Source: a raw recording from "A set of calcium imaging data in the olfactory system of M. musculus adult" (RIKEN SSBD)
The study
The authors use in vivo two-photon GCaMP imaging of sensory neurons, their axon terminals in the olfactory bulb, and mitral/tufted cells, to compare activity during nasal airflow and during odors at several dilutions.

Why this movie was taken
It is one trial of a concentration series with valeraldehyde, benzaldehyde and blank (no odor) trials. Here the odor is valeraldehyde 1:8100 (read from the file label), the most dilute of the valeraldehyde trials listed with it. The mouse is living and tracheotomized, with artificial sniffing, one cycle per 0.6 s (inferred). GCaMP3 (brighter when calcium rises) is in mitral/tufted cells; that these are dendrites in glomeruli is inferred. Both panels show the same 501 x 24 µm strip. Top: fluorescence in gray. Bottom: dF/F against the mean of 48-53 s, blurred; black no change, red +30%, yellow +80%, white +150% or more, blue -25%, cyan -50%. Frames are 0.111 s apart, each the mean of 3 scans, from 48.0 to 69.8 s of a 73 s recording. Stimulus times are not recorded; onset near 55 s is an estimate from sampled trials of the series, and the end is unknown. No motion or bleaching correction.

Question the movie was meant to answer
Does mitral/tufted cell calcium change around the presentation of this dilute odor or with the sniff cycle, and if so where along the strip, when and in which direction?

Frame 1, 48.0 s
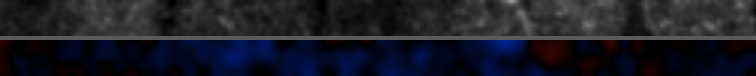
Mitral and tufted cells are the output neurons of the olfactory bulb. Each typically sends one apical dendrite into a single glomerulus, where its tuft receives glutamate from the axons of sensory neurons that share one odorant receptor. Periglomerular and short-axon cells shape that input locally, so a tuft's calcium can rise with excitation or fall when inhibition cuts its ongoing firing. Sensory neurons are also known to respond to airflow itself, so each artificial sniff, about every 0.6 s, may drive these tufts without odor. The experiment asks whether very dilute valeraldehyde adds to, reshapes or suppresses that rhythm.

The strip is in its pre-odor state. GCaMP3 in the cells outlines patches of mottled neuropil, probably the dendritic tufts of several glomeruli, parted by dark gaps that may be vessels or unlabelled cells around glomeruli. A thin bright process, likely a dendrite, borders one of the brighter patches. Calcium signal is modestly below the baseline average across much of the dimmer neuropil on one side of this process, and slightly above it in small spots just beyond. This could be the trough of a sniff-locked cycle, but one frame cannot separate that from slow drift, slight tissue movement or noise in dim tissue.

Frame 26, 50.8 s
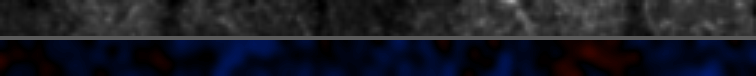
Before the estimated odor onset, the mitral/tufted tufts are already following the artificial sniff. Calcium in the territory beside the thin process peaks at about 48.8, 49.4, 50.0 and 50.5 s and sinks between, a steady 0.6 s cycle spanning roughly 10% either side of baseline. So regular a rhythm, at the inferred pump period, makes slow drift a poor explanation and airflow-driven input the likely one. A blank trial of this strip shows the same rhythm in the same territory, so it needs no odor.

The drive is unequal. The dim neighbor follows at about 5% either side, while the glomerulus at the end of the strip barely moves, about 2%. The patch beyond the process joins the 48.8 s peak but not the one at 50.5 s, so the process marks a functional border. The mottled tuft region bounded by dark gaps stays 5-8% low for about a second without a clear sniff cycle. This supports separate glomerular territories, each probably with its own receptor-specific input and local inhibition.

Small depth movements with each sniff could contribute. Any response to dilute valeraldehyde must exceed this baseline variation.

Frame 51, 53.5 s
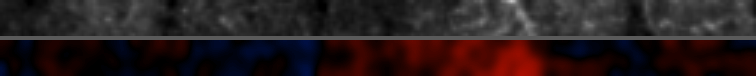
Before the estimated odor onset, the territory bordering the thin process keeps following every sniff. Its calcium peaks at 51.1, 51.8, 52.3, 53.0 and 53.5 s with troughs between, so the cycle stays at 0.6 s; only its size varies. The deepest trough, about -12%, comes at 52.6 s and the highest peak, about +14%, at 53.5 s. The swings end sharply at the process, so this looks like one glomerulus with its own airflow drive rather than a bulb-wide change.

Other territories wander more slowly. The mottled one across a dark gap is raised by 5-10% for about a second, from 51.1 to 51.9 s, and is slightly low again by 53.3 s. The patch beyond the process sinks to about -8% near 52.0 s and then recovers. Such slow changes span several sniffs, so they probably reflect local circuit state or spontaneous activity more than airflow; the mottled territory does the same in a blank trial.

The process dims and brightens with its territory, so shared dendritic calcium or a small focus shift could contribute. The 53.5 s rise alone is not evidence of odor.

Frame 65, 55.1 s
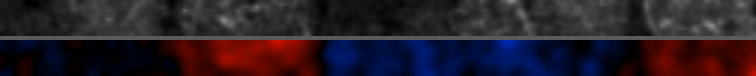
The tuft territory bordering the thin process keeps its sniff rhythm, now slightly stronger. Calcium peaks at 53.5, 54.2 and 54.8 s, reaching about +19% at 54.2 s, with troughs at 53.9, 54.4 and 55.1 s. The patch beyond the process joins only one of these sniffs, rising to about +13% at 54.2-54.3 s, so airflow recruits it irregularly.

A mottled territory bounded by dark gaps behaves differently: GCaMP3 signal climbs from 53.9 s with small sniff ripples, sags at 54.5 s but stays above baseline, and reaches about +14% at 55.1 s. This began before the estimated onset, so odor cannot be assigned as its cause.

At 55.1 s the process-bordering tuft and its dim neighbor fall to about -8%, but this is their regular trough and needs no lateral inhibition. In the same frame the glomerulus at the end of the strip rises to about +9%. It had kept within about 5% of baseline until now, so this small step already stands out, though one frame cannot show what follows.

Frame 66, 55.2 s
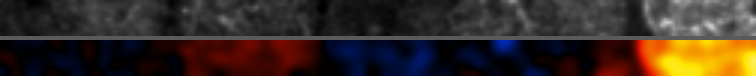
The tufts of one glomerulus at the end of the strip have fired into a strong, abrupt calcium rise, far beyond the earlier swings of 10-20% elsewhere and of about 5% in this glomerulus. Within one 0.11 s step, GCaMP3 signal goes from about +9% to roughly +70% across the whole visible territory and stops sharply at its curved border. The same bright spots intensify in place, so a focus shift is unlikely.

So steep and uniform a rise suggests a near-synchronous burst in sister mitral/tufted cells, probably driven by glutamate from their shared sensory axons and amplified within the glomerulus. The timing fits the estimated odor onset, and the same glomerulus shows no such burst in a blank trial, so a sensitive receptor detecting dilute valeraldehyde is the likely cause and airflow alone is not.

The mottled territory meanwhile eases to about +10%, and the process-bordering tuft recovers toward baseline, as its sniff rhythm predicts. Its dim neighbor stays low, and no new widespread suppression accompanies the burst.

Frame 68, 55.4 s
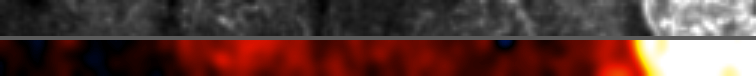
The mitral/tufted tufts of the end glomerulus are still being driven hard: calcium doubles from about +70% to about +140% at 55.3 s and passes the +150% display limit at 55.4 s, where the fluorescence itself suggests about +165%. A rise over several frames fits a burst of spikes and sustained glutamate input, with GCaMP3's slow kinetics lagging the firing. Nothing like it occurs in a blank trial, strengthening an odor response.

Much of the strip also rises, but weakly. The process-bordering tuft goes from low to about +8% at the next peak of its sniff rhythm. The dim neighbor climbs further than in earlier sniffs, to about +13%; it makes a similar jump at this time in the blank trial, so a change in airflow when the valve switches is a likelier cause than odor. The mottled territory reaches about +19%. The patch flanking the active glomerulus also brightens, most strongly near the gap, perhaps partly from scattered light and blur. The far-end territory stays near baseline, and no broad lateral inhibition is visible yet.

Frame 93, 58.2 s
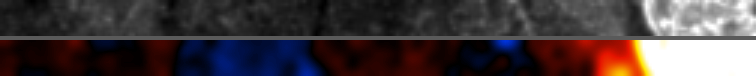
The end glomerulus's mitral/tufted tufts are being re-driven on each sniff. The dF/F display is mostly clipped, but the fluorescence pulses every 0.6 s: peaks near +190-210% at 55.9, 56.5, 57.1 and 57.7 s, with troughs falling from about +160% at 56.2 s to about +140% at 58.0 s. Each inhalation probably brings fresh valeraldehyde to the sensory neurons, and GCaMP3's slow decay bridges the gaps, leaving a raised plateau. The peaks come about 0.08 s earlier in the cycle than this glomerulus's weak pre-odor peaks, while the process-bordering tuft keeps its timing. In other work, stronger odor input shortens the latency of sensory and mitral/tufted cells [PMC6306510].

The flanking patch stays raised, about +40% beside the gap and fading to about +10% near the process; scattered light may contribute. The dim neighbor also rides higher, averaging about +8% and peaking near +20% at 57.8 s, more than in the blank trial. The mottled territory is back near baseline by 55.9 s, peaks briefly at 57.3 s and ends about 7% low. The process-bordering tuft dips to about -10% in each trough but recovers each time, so steady suppression is not evident.

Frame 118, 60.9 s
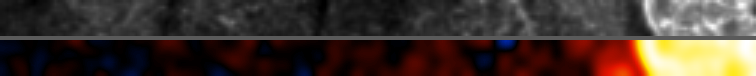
The mitral/tufted tufts of the end glomerulus are still strongly driven more than five seconds after their burst, but each sniff now raises them slightly less. Calcium peaks at 58.3, 58.8, 59.5, 60.1 and 60.7 s, easing from about +190% to +170%, and the troughs sink from about +130% at 58.6 s to about +120% by 60.4 s. The low value at 60.9 s is simply the next trough. The slow decline across successive sniffs, from peaks above +200% early in the response, is the better hint of adaptation in sensory input or growing local inhibition; glomerular responses in mice are known to habituate during prolonged odor [PMC5951802]. The other territories do not fade in parallel, so bleaching is unlikely, though a focus change is possible.

Elsewhere the process-bordering tuft keeps its sniff cycle, averaging only a few percent below baseline as in a blank trial, and the dim neighbor still averages about +5%. The flanking patch fades with the end glomerulus. One small focus beside the thin process, at the edge of the view, reads low in most frames; a very small displacement of a bright structure there is the likelier cause. Broad, steady suppression is still absent.

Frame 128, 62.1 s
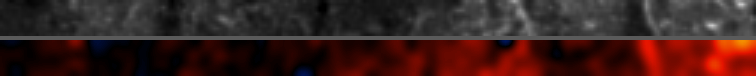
The end glomerulus's mitral/tufted tufts have lost their strong drive. Their last odor-driven peak, about +140% at 61.2-61.3 s, is weaker than the one before. Calcium then falls to about +95% at 61.5 s, +55% at 61.7 s and +20-25% across much of the territory by 62.1 s, halving about every 0.3 s, while a few foci stay near +50%, perhaps dendrites clearing calcium more slowly.

The next strong peak, due near 61.9 s, does not come. The process-bordering tuft still peaks at 61.4 and 61.9-62.0 s, at about +15%, and its dim neighbor follows, so sniffing continues without its strong odor drive. Odor removal about six seconds after the burst fits best: responses to the stronger valeraldehyde and to benzaldehyde in other trials of this strip also collapse at 61.5 s.

The flanking patch rises briefly to about +17% at 61.6 s, with a new bright spot, as the glomerulus falls. Scattered light cannot explain this. Release from lateral inhibition might, but the same patch brightens abruptly in a blank trial with no strong response to be released from, so a spontaneous burst is at least as likely.

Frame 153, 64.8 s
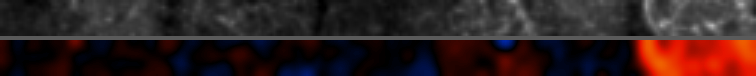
The end glomerulus's mitral/tufted tufts keep answering every sniff after losing their strong drive. Calcium peaks at 62.5, 63.2, 63.7, 64.3 and nearly 64.9 s, 0.6 s apart, and returns to about +15% between. The peaks grow from about +28% to +37% over the first three sniffs and then level off, so there is a small recovery after the collapse. Before odor, a sniff moved this glomerulus by only about 2% either side of baseline; now it is about 10%, around an average of +24%. In a blank trial the glomerulus is back near baseline at this stage, so ordinary airflow is a poor explanation. Residual valeraldehyde in the nose or delivery line, or persistently excitable tufts, fits better; small responses after odor have been attributed to incomplete clearance in similar work [PMC6597857].

The curved border swings with the same sniffs but higher, up to about +50%, so its dendrites probably receive more drive.

The process-bordering tuft also keeps its cycle, largest at about +21% at 62.5 s. The flanking patch is slightly low from 62.5 s onward, so its earlier rise was transient and lasting release from inhibition is unlikely.

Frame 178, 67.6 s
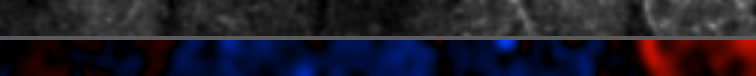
The end glomerulus's mitral/tufted tufts still respond to each sniff, but the response is fading. Calcium peaks every 0.6 s, at about +35% at 64.9 s, +33% at 66.1 s, +30% at 66.7 s and +25% at 67.3 s, and the troughs sink from about +14% to +8% by 67.6 s. These swings are several times larger than this glomerulus's pre-odor cycle, so a residual odor response, slowly clearing, is likelier than ordinary airflow drive.

The border swings in phase with the interior, from about +25% in troughs to above +50% at peaks. A static tissue shift would not pulse this way, and a slowly clearing dendrite would not fall so fast, so stronger drive at the border fits best.

Other territories keep separate strengths. At the 65.5 s sniff the process-bordering tuft hardly rises while the mottled territory reaches about +20%; at 66.1 s the process-bordering tuft recovers to about +15% and the flanking patch joins at about +10%, as the mottled one stays near baseline. By 67.6 s the process-bordering tuft, mottled territory, flanking patch and dim neighbor are about 5% low, but one shared trough does not show lasting inhibition.

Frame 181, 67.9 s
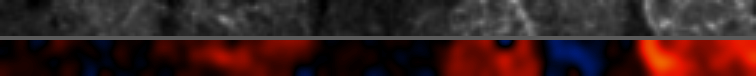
The mitral/tufted tufts rise together out of their shared trough, probably on a single sniff, so that trough was not lasting inhibition. Calcium stays low through 67.7 s. The process-bordering tuft and end glomerulus then begin rising at 67.8 s, and the mottled territory follows about one frame later. By 67.9 s the first and last reach roughly +10-15%, while the end glomerulus climbs to about +20% inside and +45% at its border. Staggered onsets suggest glomeruli differ in how quickly airflow recruits them, though one 0.11 s step is the limit of timing here.

The dim neighbor only returns to baseline, and the patch between the process and end glomerulus stays about 6% low. Its failure to join argues against a uniform focus shift and could reflect lateral inhibition or simply weak airflow drive. More than six seconds after the strong drive ended, the end glomerulus still answers the sniff with a swing several times its pre-odor size, so some residual odor or lasting excitability probably adds to airflow.

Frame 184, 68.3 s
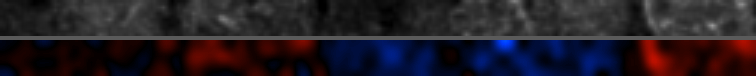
The mitral/tufted tufts are relaxing after one probable sniff response, each territory at its own pace. Calcium in the process-bordering tuft falls first, from about +15% at 67.9 s to near baseline at 68.1 s and about -7% at 68.3 s. The end glomerulus declines steadily, its interior from about +20% to +6% and its border to about +20%. The mottled territory peaks around 68.0 s and is still slightly raised at 68.3 s, so its later onset is matched by a later fall.

From the trough near 67.7 s to this one is about 0.6 s, one artificial sniff. The timing is therefore set by airflow, but it cannot tell clean air from air carrying leftover odor; the end glomerulus's large swing suggests the latter. Because the baseline averages over sniffs, values below it may only mean a pause in firing.

The dim neighbor drops to about -6%. The patch between the process and end glomerulus stays low throughout, making a simple later sniff phase less likely; local inhibition or weak drive remains possible, as does a small tissue shift.

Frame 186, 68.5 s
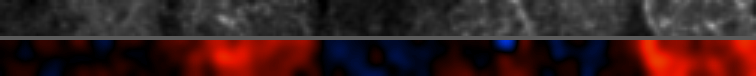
The mitral/tufted tufts enter another probable sniff response, about 0.6 s after the last began, but share it unequally. Calcium in the mottled territory climbs from about +6% to +18% by 68.5 s. The end glomerulus follows a similar course, its interior going from about +6% to +18% and its border to about +35%. The process-bordering tuft only recovers from about -7% to slightly above baseline, far weaker than its +15% one cycle earlier, so drive or inhibition varies from sniff to sniff.

The mottled territory is already rising at 68.4 s, no later than the others, so its one-frame lag on the previous sniff was not a fixed recruitment delay. It had not returned to baseline, so leftover calcium probably adds to its peak.

The dim neighbor and the patch beyond the process become less negative, so any suppression there is easing rather than deepening. The end glomerulus nearly repeats its previous amplitude without regaining its plateau, as a slowly fading residual response carried on each sniff would.

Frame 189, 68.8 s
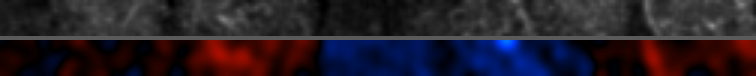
The mitral/tufted tufts are relaxing from this sniff response in sequence. Calcium in the end glomerulus starts falling at 68.6 s, first in part of its interior, and by 68.8 s the interior is back to about +5% and the border to roughly +20%. The mottled territory peaks at 68.6 s, at about +24% and again about one frame later, and is still near +10%. Both peaks come roughly 0.6 s after the previous ones, so each sniff continues to set the timing, whether the air is clean or carries a trace of odor.

The process-bordering tuft and its dim neighbor hover near baseline at 68.6 s, then sink together to about -10% by 68.8 s, so the easing noted earlier was brief. The dip now crosses the thin process into the adjoining part of the next patch but stops sharply at the dark gap before the mottled territory. Weak sniff drive followed by a pause in firing could explain it; shared local inhibition or a small focus shift is also possible. The far-end territory stays near baseline.

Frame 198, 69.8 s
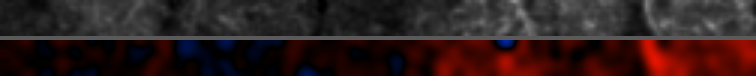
The mitral/tufted tufts go through two more probable sniff responses. Calcium in the end glomerulus peaks at about +20% at 69.1 s, falls to around +5% by 69.5 s and is up again, to about +14%, at 69.7-69.8 s. With the peaks near 67.9 and 68.5 s, these continue the 0.6 s cycle present since before odor. The size is what has changed: each sniff still moves this glomerulus several times more than before odor, and in a blank trial it is nearly flat at this stage. Residual odor or lasting excitability, slowly waning, fits better than airflow alone.

The process-bordering tuft recovers from its weak cycle, reaching about +13% at 69.1 s, dipping near -5% at 69.5 s and rising again. The mottled territory instead fades to slightly below baseline by 69.5 s and largely misses the last sniff, so recruitment varies between cycles. The patch beyond the process stays about 5% low at 69.1-69.2 s but is slightly raised by 69.8 s, so any local inhibition there is not lasting.

Only the end glomerulus showed a strong, sustained rise, probably its response to dilute valeraldehyde. The blank trial has no such burst, though stimulus times remain unrecorded and this is one trial.

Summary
Mitral/tufted cell tufts in a glomerulus sum glutamate from sensory axons that typically share one receptor, and local interneurons adjust that drive. From 48.0 to 55.0 s, the process-bordering tuft rose and fell by about 10% every 0.6 s, its dim neighbor by about 5% and the end glomerulus by about 2%, as airflow-driven activity would produce; the mottled territory wandered more slowly. The end glomerulus began rising at 55.1 s, jumped to about +70% at 55.2 s, stopping sharply at its border, and passed the +150% display limit at 55.4 s. It then pulsed on every sniff, with fluorescence peaks easing from above +200% near 56 s to about +170% at 60.7 s and troughs from about +160% to +120%. After a last peak at 61.3 s it fell to about +20-25% by 62.1 s. Each sniff then still raised it to +25-37% until about 67.3 s and about +20% near 69 s. The dim neighbor averaged about 8% high early in the response, and the patch flanking the end glomerulus was raised, partly perhaps by scattered light. No other territory showed a comparable sustained response.

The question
The movie answers yes, in one glomerulus. Calcium rose strongly in the end glomerulus from 55.1-55.2 s to about 61.3 s (55.2 s frame). In a blank trial of the same strip it rose slowly, to about +20% at most, and without a burst; stronger valeraldehyde also drove it. Dilute valeraldehyde is therefore the likely cause, though stimulus times are unrecorded and this is one trial. Sniff-locked change is clear at 0.6 s in the process-bordering tuft, dim neighbor and end glomerulus, with and without odor; airflow itself was not recorded. Odor multiplied the end glomerulus's sniff-locked swing from about 2% to about 25% either side of its mean. Decreases were brief or local, mostly 5-12%; the process-bordering tuft's average stayed close to that in the blank trial, so no sustained, widespread suppression appeared.

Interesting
1. After the strong drive ended, the end glomerulus stayed about 20% above baseline with sniff swings of about 10% either side, against about 1% in the blank trial. The after-response was larger after 1:900 valeraldehyde. Lingering odor or lasting excitability could do this. Moderate confidence; measure odor in the nose with a photoionization detector and image the sensory terminals.

2. During odor, the end glomerulus peaked about 0.08 s earlier in each sniff than before, then shifted partly back, while the process-bordering tuft kept its timing. The 1:900 trial shows a similar advance; the blank does not. Stronger input is known to shorten latency [PMC6306510]. Moderate confidence, since the shift is under one frame; repeat with faster scans and recorded airflow.

3. The end glomerulus's border swung with each sniff after 62.5 s but reached about +50%, well above its interior. Because it rose and fell in step, stronger drive fits better than slow clearance or a static shift; in-plane movement was only about 0.1 µm. Low confidence, since depth was not tracked; test with volumetric imaging and sparse labeling of single cells.

